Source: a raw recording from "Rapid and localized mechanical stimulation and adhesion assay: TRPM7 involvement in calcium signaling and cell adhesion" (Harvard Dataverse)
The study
The authors vibrate a soft gel beside human umbilical vein endothelial cells (HUVECs) with a glass probe and follow intracellular calcium. One series varies the gel coating; another compares TRPM7 siRNA with non-targeting siRNA.

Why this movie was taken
It is one of many single-field recordings in the coating series, collected to compare calcium across coatings; it was not chosen for what it shows. The label FN is read as low fibronectin: 20 kPa polyacrylamide with 5% of the normal fibronectin, no crosslinker, no siRNA, 37 °C. Left: DIC. Right: same field, YPet/ECFP ratio of the Cameleon calcium sensor (higher = more calcium; blue ≤1.5, cyan 2.0, green 2.7, yellow 3.7, red ≥5). Brightness follows sensor fluorescence; colour in dim areas is unreliable. 40x widefield; about 0.4 µm per pixel, inferred. The 16 frames are uneven: 0-150 s every 30 s, then 250, 256, 266-316 every 10 s, 346 and 376 s. In the 150-250 s gap (frames 6-7) the probe was set about 6 µm from the cell edge, vibrated briefly (about 207 Hz) and lifted. Vibration is not filmed; probe position is not logged. Fluorescence is smoothed and background-subtracted, without bleach or drift correction.

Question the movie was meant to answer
Does the cell's calcium ratio differ before and after the vibration on this coating, and if so where and for how long?

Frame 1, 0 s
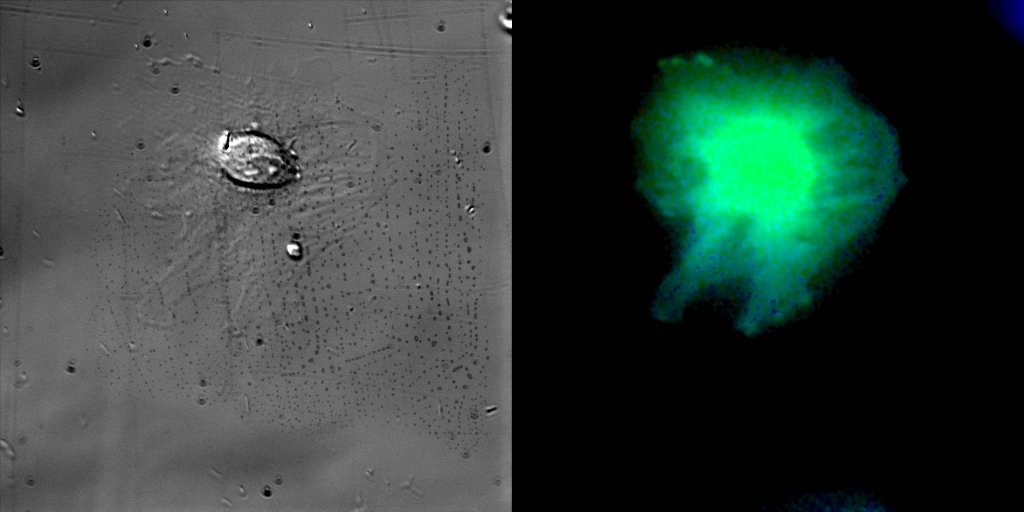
A single human endothelial cell (HUVEC) is spread on a soft gel and appears to be at calcium rest. In a cell like this, calcium pumps in the plasma membrane and ER hold cytosolic calcium near 100 nM, far below the levels outside and in the ER. Opening membrane channels, including stretch-sensitive ones such as TRPM7 or Piezo1, or ER IP3 receptors can therefore raise it within seconds. In HUVECs on fully coated gels, vibration usually does this across the whole cell: calcium enters through stretch-activated channels, phospholipase C and ER release spread the rise, and myosin activity and intact actin are needed [PMC3203865]. Integrins bound to fibronectin link the gel to that actin. With only 5% of the usual fibronectin, there may be fewer such links, so the coming vibration tests whether force still reaches the calcium machinery.

The cell has nonetheless spread to roughly 110 µm, with a thick nuclear region, a thin lamella and two blunt extensions on one side. Fine ridges radiate from the cell body, perhaps stress fibres or membrane folds under tension. Cameleon reports a fairly even, low-to-middle ratio, about 2.3–2.45 over the body, with no hot spot or wave. It falls to about 2.1–2.2 toward the extensions and one flank, where weak signal makes it less reliable. One frame cannot show whether this baseline is steady.

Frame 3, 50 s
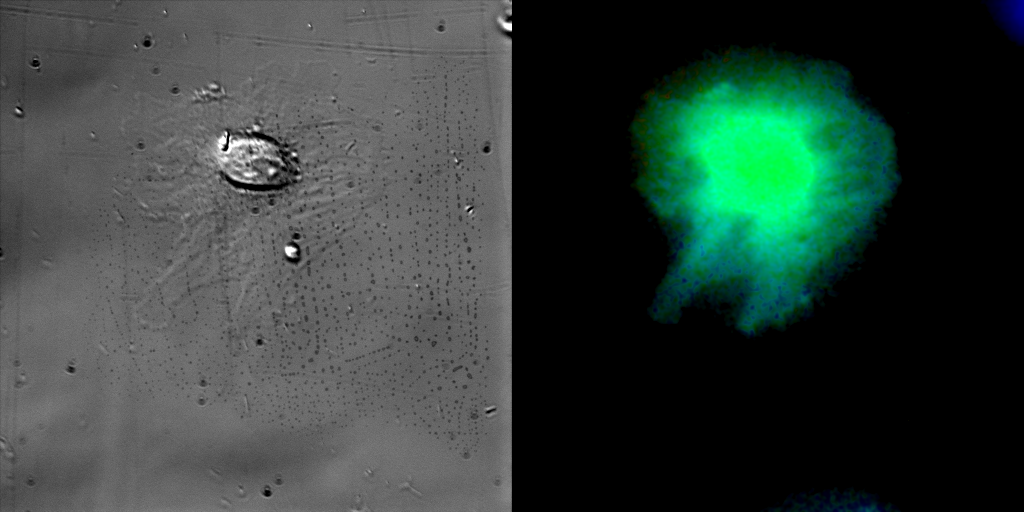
The cell stays near calcium rest while its cortex remodels: a membrane ruffle near the margin beyond the nucleus, opposite the two extensions, moves inward. The ruffle begins as a thin, beaded fold close to the edge, then travels roughly 14 µm toward the nucleus and gathers into a compact clump, covering about 3 µm in the first 30 s and 11 µm in the second. The lamella edge there hardly retreats, so the fold is probably sweeping back over the upper surface rather than marking detachment. In other cells, Rac-driven actin polymerisation raises such ruffles, which fold backward and can wave toward the cell centre within about a minute [PMC11507850]. Cameleon looks brighter in the fold, probably because the folded cytoplasm is thicker; its ratio, about 2.3, matches its surroundings. One flank beside the nucleus creeps in by about 2 µm, perhaps a first sign that its adhesions carry uneven load.

Over the nuclear region the ratio is flat for 30 s, then stands about 3% higher (2.40 to 2.47) at 60 s, without a wave or hot spot. Smaller rises appear elsewhere in the cell, so this could be a mild calcium fluctuation or frame-to-frame variation in the measurement; a small later change would need to exceed it.

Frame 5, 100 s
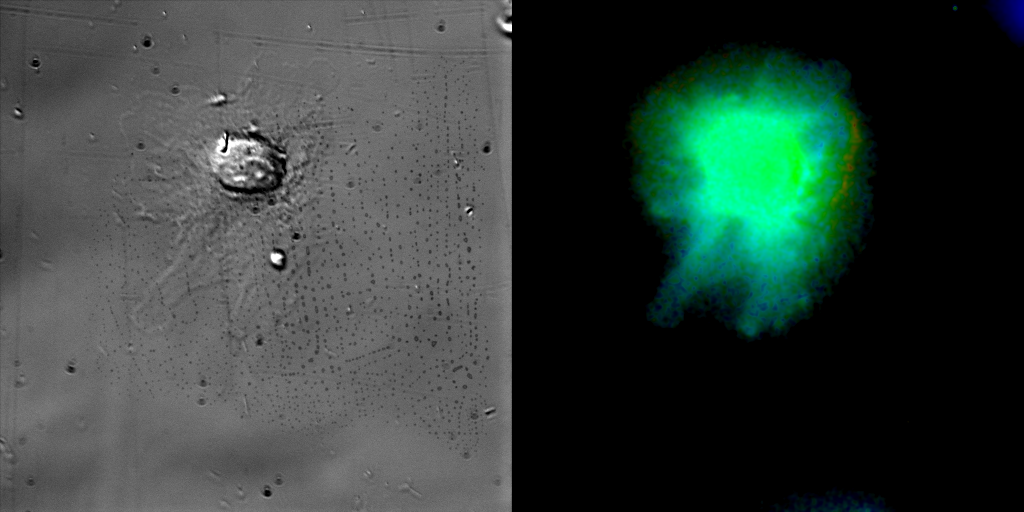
The cell is losing its grip on one side: the margin of one flank snaps inward about 12–14 µm, almost all in the second half of the interval, while the opposite lamella and the two extensions hold. The nuclear region shifts about 3 µm away from the retracting side and rounds up, and the radiating ridges there collapse into short wrinkles. Probably adhesions gave way under actomyosin tension, letting the lamella recoil; sparse fibronectin could make this easier, but one cell cannot show it. The retraction precedes the scheduled vibration, so it appears spontaneous.

Cameleon gives a high ratio, locally above 3, in a thin rim inside the retracting edge, and a weaker rise along the nuclear region's same side, with a lower band between. The bands follow the steepness of the sensor signal, as expected if the cell moved about 1–1.5 µm between the two channel exposures, and a margin recoiling this fast could do that. In other cells myosin-driven traction opens Piezo1 and gives local calcium flickers [PMC6685976], so a small local entry cannot be excluded. Over the body the ratio returns from its brief 60 s rise to about 2.40. The ruffle clump compacts further, moving about 6 µm.

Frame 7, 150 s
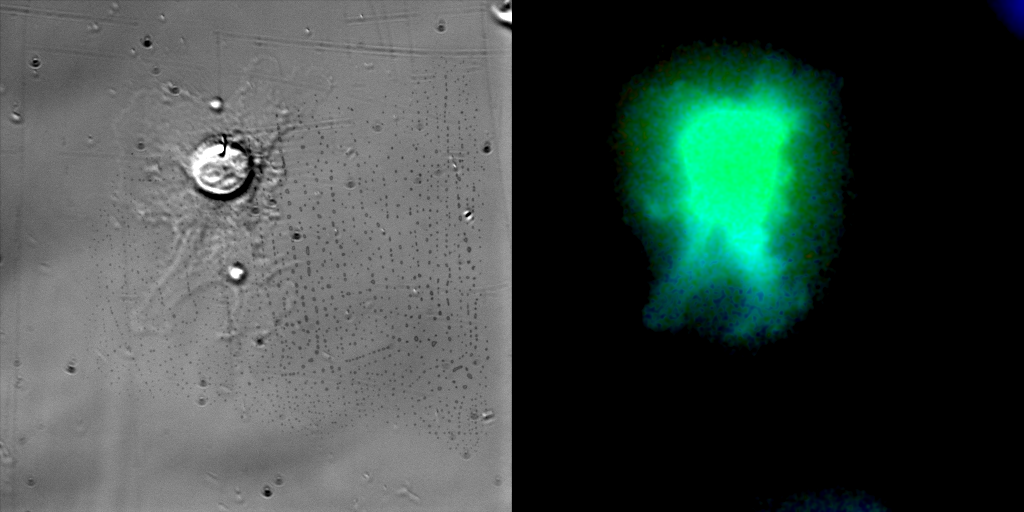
The cell keeps withdrawing from its detached side, and this interval also contains the vibration. By the recording schedule the frames fall at 120, 150 and 250 s, with the stimulus inside the last 100 s. Before it, the freed margin draws in another 7–8 µm in 30 s and the nuclear region slides about 3.5 µm toward the attached lamella. Across the gap the margin moves only about 3 µm more, while the nuclear region slides a further 6 µm and rounds into a dome. The average pace falls, but whether the contraction was simply running down or the probe altered it cannot be told.

The wrinkled cortex follows and a particle on or beside the cell moves about 9 and then 8 µm the same way, suggesting that the whole cortex is being pulled. Both extension tips stay close to their places, and the attached lamella's edge advances about 4 µm across the gap, so adhesions on that side probably still hold. In other cells, partial loss of adhesion itself triggers ROCK-dependent cortical contraction and rounding [PMC10165398]; a similar feedback may act here.

Cytoplasm gathers into a wedge that tapers into the extension nearer the retracting side, so Cameleon brightens there, probably through thickening; its ratio stays low. The high-ratio rim is gone by 150 s although some motion continues, which fits either a motion artefact or a brief local calcium entry.

Over the nuclear region the ratio is 2.40 at 150 s and 2.36 at 250 s. Neither the large contraction nor the vibration leaves a raised calcium level in these frames.

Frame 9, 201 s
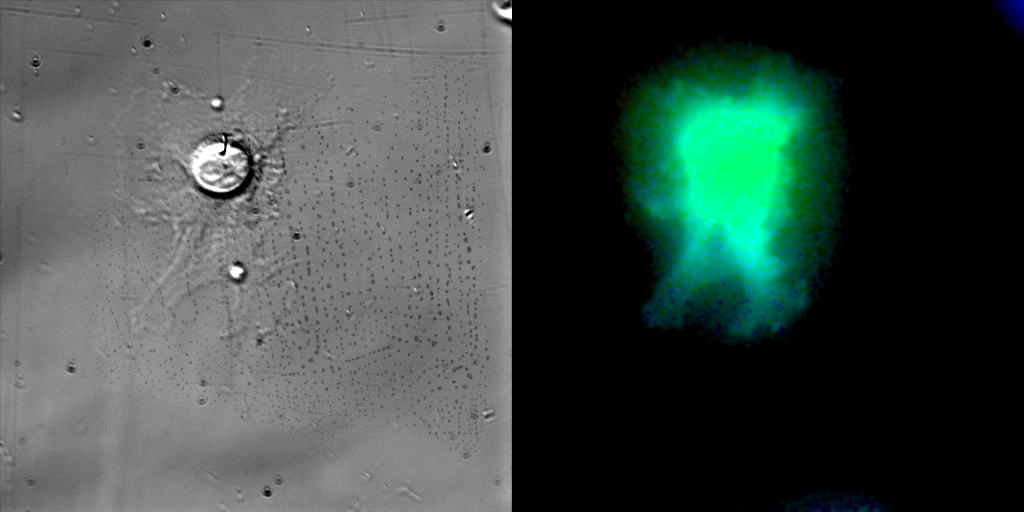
The cell holds its shape and shows no calcium rise: the rounded nuclear region stays put, the lamella and both extensions keep their places, and no wave or hot spot appears. By the recording schedule, these frames fall at about 250, 256 and 266 s, after the vibration, when a response should be easiest to see. In sibling recordings with the same stimulus, the first frames after the gap catch it: one HUVEC on the same low coating rises across the whole cell and takes over a minute to fall, and another shows only a weak local rise that clears in about 15 s.

Here Cameleon's ratio over the nuclear region is 2.32–2.36, about 2% below its usual pre-vibration value of 2.40. That is the wrong direction for a calcium rise and could be bleaching, drift or the changed cell shape. Either no strong response occurred, or calcium entry was brief enough for pumps to clear before 250 s. The anchored extensions suggest that remaining adhesions still bear load, so failed force transfer is not established.

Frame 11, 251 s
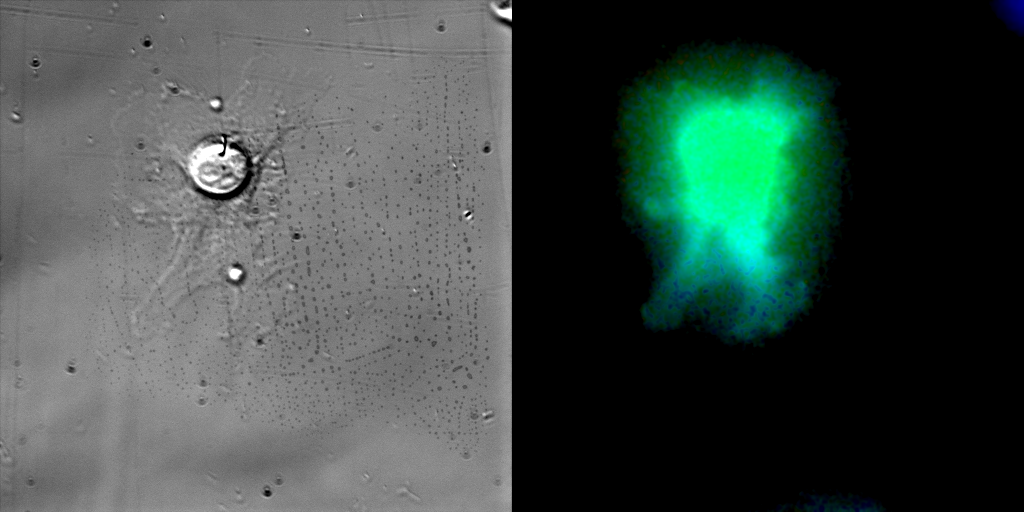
The cell remains near calcium rest while its contracted body makes small adjustments. By the recording schedule this interval runs from about 266 to 286 s, so it tests for a delayed or oscillating response to the vibration, and none appears: Cameleon's ratio stays at 2.35–2.37 over the nuclear region and changes by only 1–2% over the body, with no wave or repeated spike. IP3-driven ER release can produce slower oscillations in other endothelial cells, but nothing suggests it here. A transient that ended before 250 s remains possible.

The rounded nuclear region creeps about 1 µm toward the attached lamella, and the cytoplasm on the freed side draws in by a similar amount, where a taut ridge sharpens beside the nucleus. Probably residual actomyosin tension is still pulling the cortex inward. Cameleon shifts slightly in brightness from the freed side toward the attached lamella without a raised ratio, which fits moving cytoplasm rather than calcium entry. Both extension tips hold, so adhesions there still resist the pull.

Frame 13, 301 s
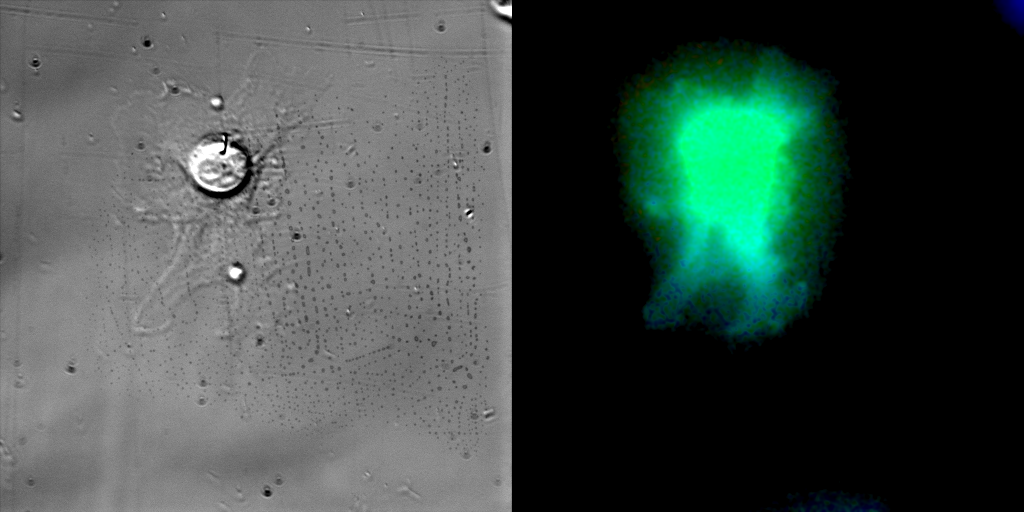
The cell stays close to calcium rest and seems to be reshaping its extensions while the nuclear region barely moves. By the recording schedule, this is about 286–306 s, well after vibration.

The far extension's margin becomes a sharper, continuous rim around its blunt tip and along the arc between the two extensions. Probably the cell's edge is thickening or pulling taut between adhesions, as actomyosin draws the free margin inward while the tips hold; a small focus change could also sharpen it. Cameleon dims slightly over the lower body and the extension bases, perhaps as cytoplasm there thins, while the lamellar clump hardly changes.

Cameleon's ratio remains at 2.35–2.38 over the nuclear region and edges up by only about 0.02–0.05 in the lower body and base of the nearer extension, without a travelling front. That is no larger than the differences between neighbouring frames, so it gives no evidence of calcium entry and no delayed response.

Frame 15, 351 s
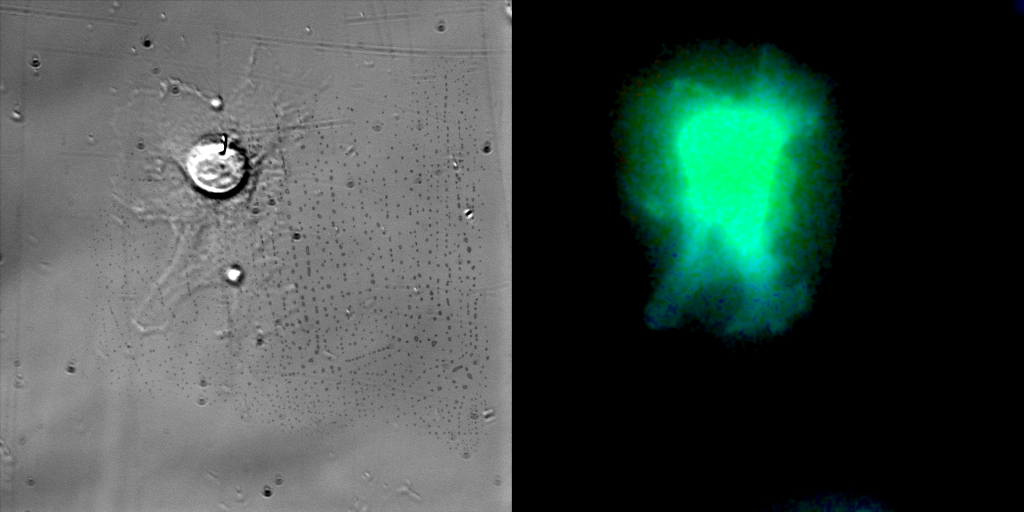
The cell remains near calcium rest and keeps making slow cortical adjustments, with no late calcium response. By the recording schedule this interval runs from about 306 to 346 s. Cameleon's ratio stays at 2.33–2.35 over the nuclear region, and the very slight rise in the lower body neither grows into a wave nor spreads, which favours slow drift or changing thickness over a calcium signal.

The nuclear region shifts about 1 µm toward the attached lamella, and its border on that side draws into a sharper point, as if pulled by a lamellar attachment. Folds sharpen along the lamella beyond the nucleus, while Cameleon brightens modestly there and beside the body on the freed side without a raised ratio. Probably cytoplasm and membrane are redistributing as actomyosin tension settles. Most of this appears in the later, longer 30 s step, so it need not mean faster contraction. Both extensions largely hold, suggesting that remaining adhesions still balance the pull.

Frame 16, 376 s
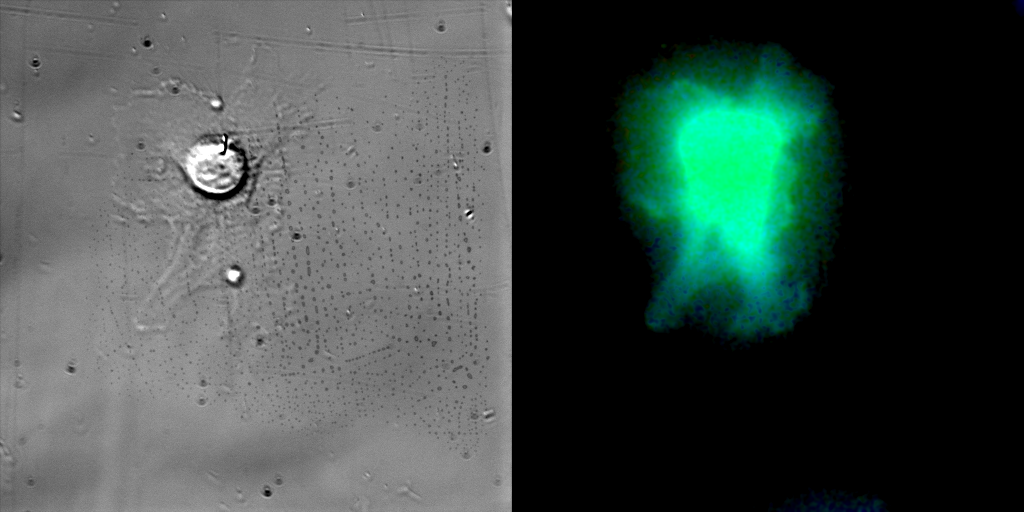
The cell stays near calcium rest to the end of the recording, but its lamella keeps folding. By the schedule this is about 346–376 s. The fold beyond the nucleus, which runs from the compacted ruffle clump toward the attached lamella, lengthens by roughly 10 µm. Probably slack cortex is buckling or the membrane is ruffling again as tension settles; DIC alone cannot say which.

Cameleon's ratio remains near 2.34 in the central body and slips by about 0.03 in the upper body and 0.07 at the margin beyond the nucleus, with no change elsewhere. With no preceding wave or hot spot, slow drift, bleaching or shape change explains this better than calcium clearance.

The body's freed side draws in by less than 1 µm and the nuclear region hardly moves, so contraction has almost stopped. Both extensions hold, so adhesions there apparently still resist. The far extension's rim softens again, so its earlier sharpening was reversible and may have been a focus change rather than lasting tautening.

Across the sampled frames, the cell shows no sustained calcium rise after vibration. A transient within the unfilmed 150–250 s gap remains possible, and one contracting cell cannot reveal whether sparse fibronectin weakened force transfer.

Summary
Endothelial cells hold cytosolic calcium low with pumps, so opening channels or IP3 receptors can raise it within seconds. Integrins and actomyosin both hold the cell to the gel and should transmit its movement inward; in HUVECs on fully coated gels the vibration response needs stretch-activated entry, ER release and actomyosin [PMC3203865]. Using schedule times, the cell starts well spread with a Cameleon ratio of about 2.3–2.45 over the body. During 0–60 s a ruffle sweeps about 14 µm toward the nucleus. Between 90 and 120 s the margin on one side recoils about 12 µm, probably because adhesions yield to contractile tension, and it retreats another 7–8 µm by 150 s. The nuclear region slides away and rounds up; about half of this shift is done by 150 s, before vibration, and the rest falls in the unfilmed 150–250 s gap. Both extensions hold and the opposite lamella's edge advances about 4 µm, so adhesions there probably still bear load. From 250 to 376 s the cell makes only small adjustments, mainly a 2 µm creep of the nuclear region and a lengthening lamellar fold, and the ratio stays at 2.32–2.38 over the nuclear region. Calcium therefore stays near rest through a large shape change.

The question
Partly answered. The cell's calcium ratio shows no rise between the frames before vibration (0–150 s) and after it (250–376 s). Over the nuclear region it is 2.40 in most frames before, with one at 2.47, and averages 2.35 after: a lasting drop of about 2%, which bleaching, drift or shape change could cause. No wave appears; the only hot spot, a thin rim at 120 s, precedes the stimulus and is probably motion. Changes of up to about 0.07 in the lower body and margins are gradual and within measurement variation. The frames at 250, 256 and 266 s are the most telling, and they show no raised ratio. In two sibling cells on the same coating, the first frame after the gap does show a rise, one strong and cell-wide for over a minute, one weak, local and gone in about 15 s. A strong response of the first kind is therefore unlikely here, but a brief or weak one that cleared inside the gap would be missed, so no place or duration can be given. The cell was also contracting before the stimulus, and one cell cannot show a coating effect.

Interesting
1. The cell retracts one side and rounds up before vibration without a lasting calcium rise. Contraction may run through Rho and ROCK, or weak adhesions may simply fail under existing tension; in HeLa cells, partial loss of adhesion itself triggers ROCK-dependent contraction [PMC10165398], so both may act in turn. The early retraction is certain, its cause is not. Traction force imaging with ROCK or myosin inhibition, on low and normal fibronectin, would separate these.

2. A thin high-ratio rim borders the retracting edge at about 120 s and is gone by 150 s. Its bands follow the slope of the sensor signal, so motion between channel exposures is most likely, but stretch-gated calcium entry is possible, since traction can open Piezo1 locally in other cells [PMC6685976]. Simultaneous two-channel imaging, a calcium-insensitive sensor and calcium-free medium would test it.

3. A ruffle folds inward before the side margin lets go. The fold could mark unstable adhesion or rising cortical contractility that leads to retraction; with one sequence, a link is only a guess. Paxillin and actin imaging across many unstimulated cells could show whether ruffles predict detachment.

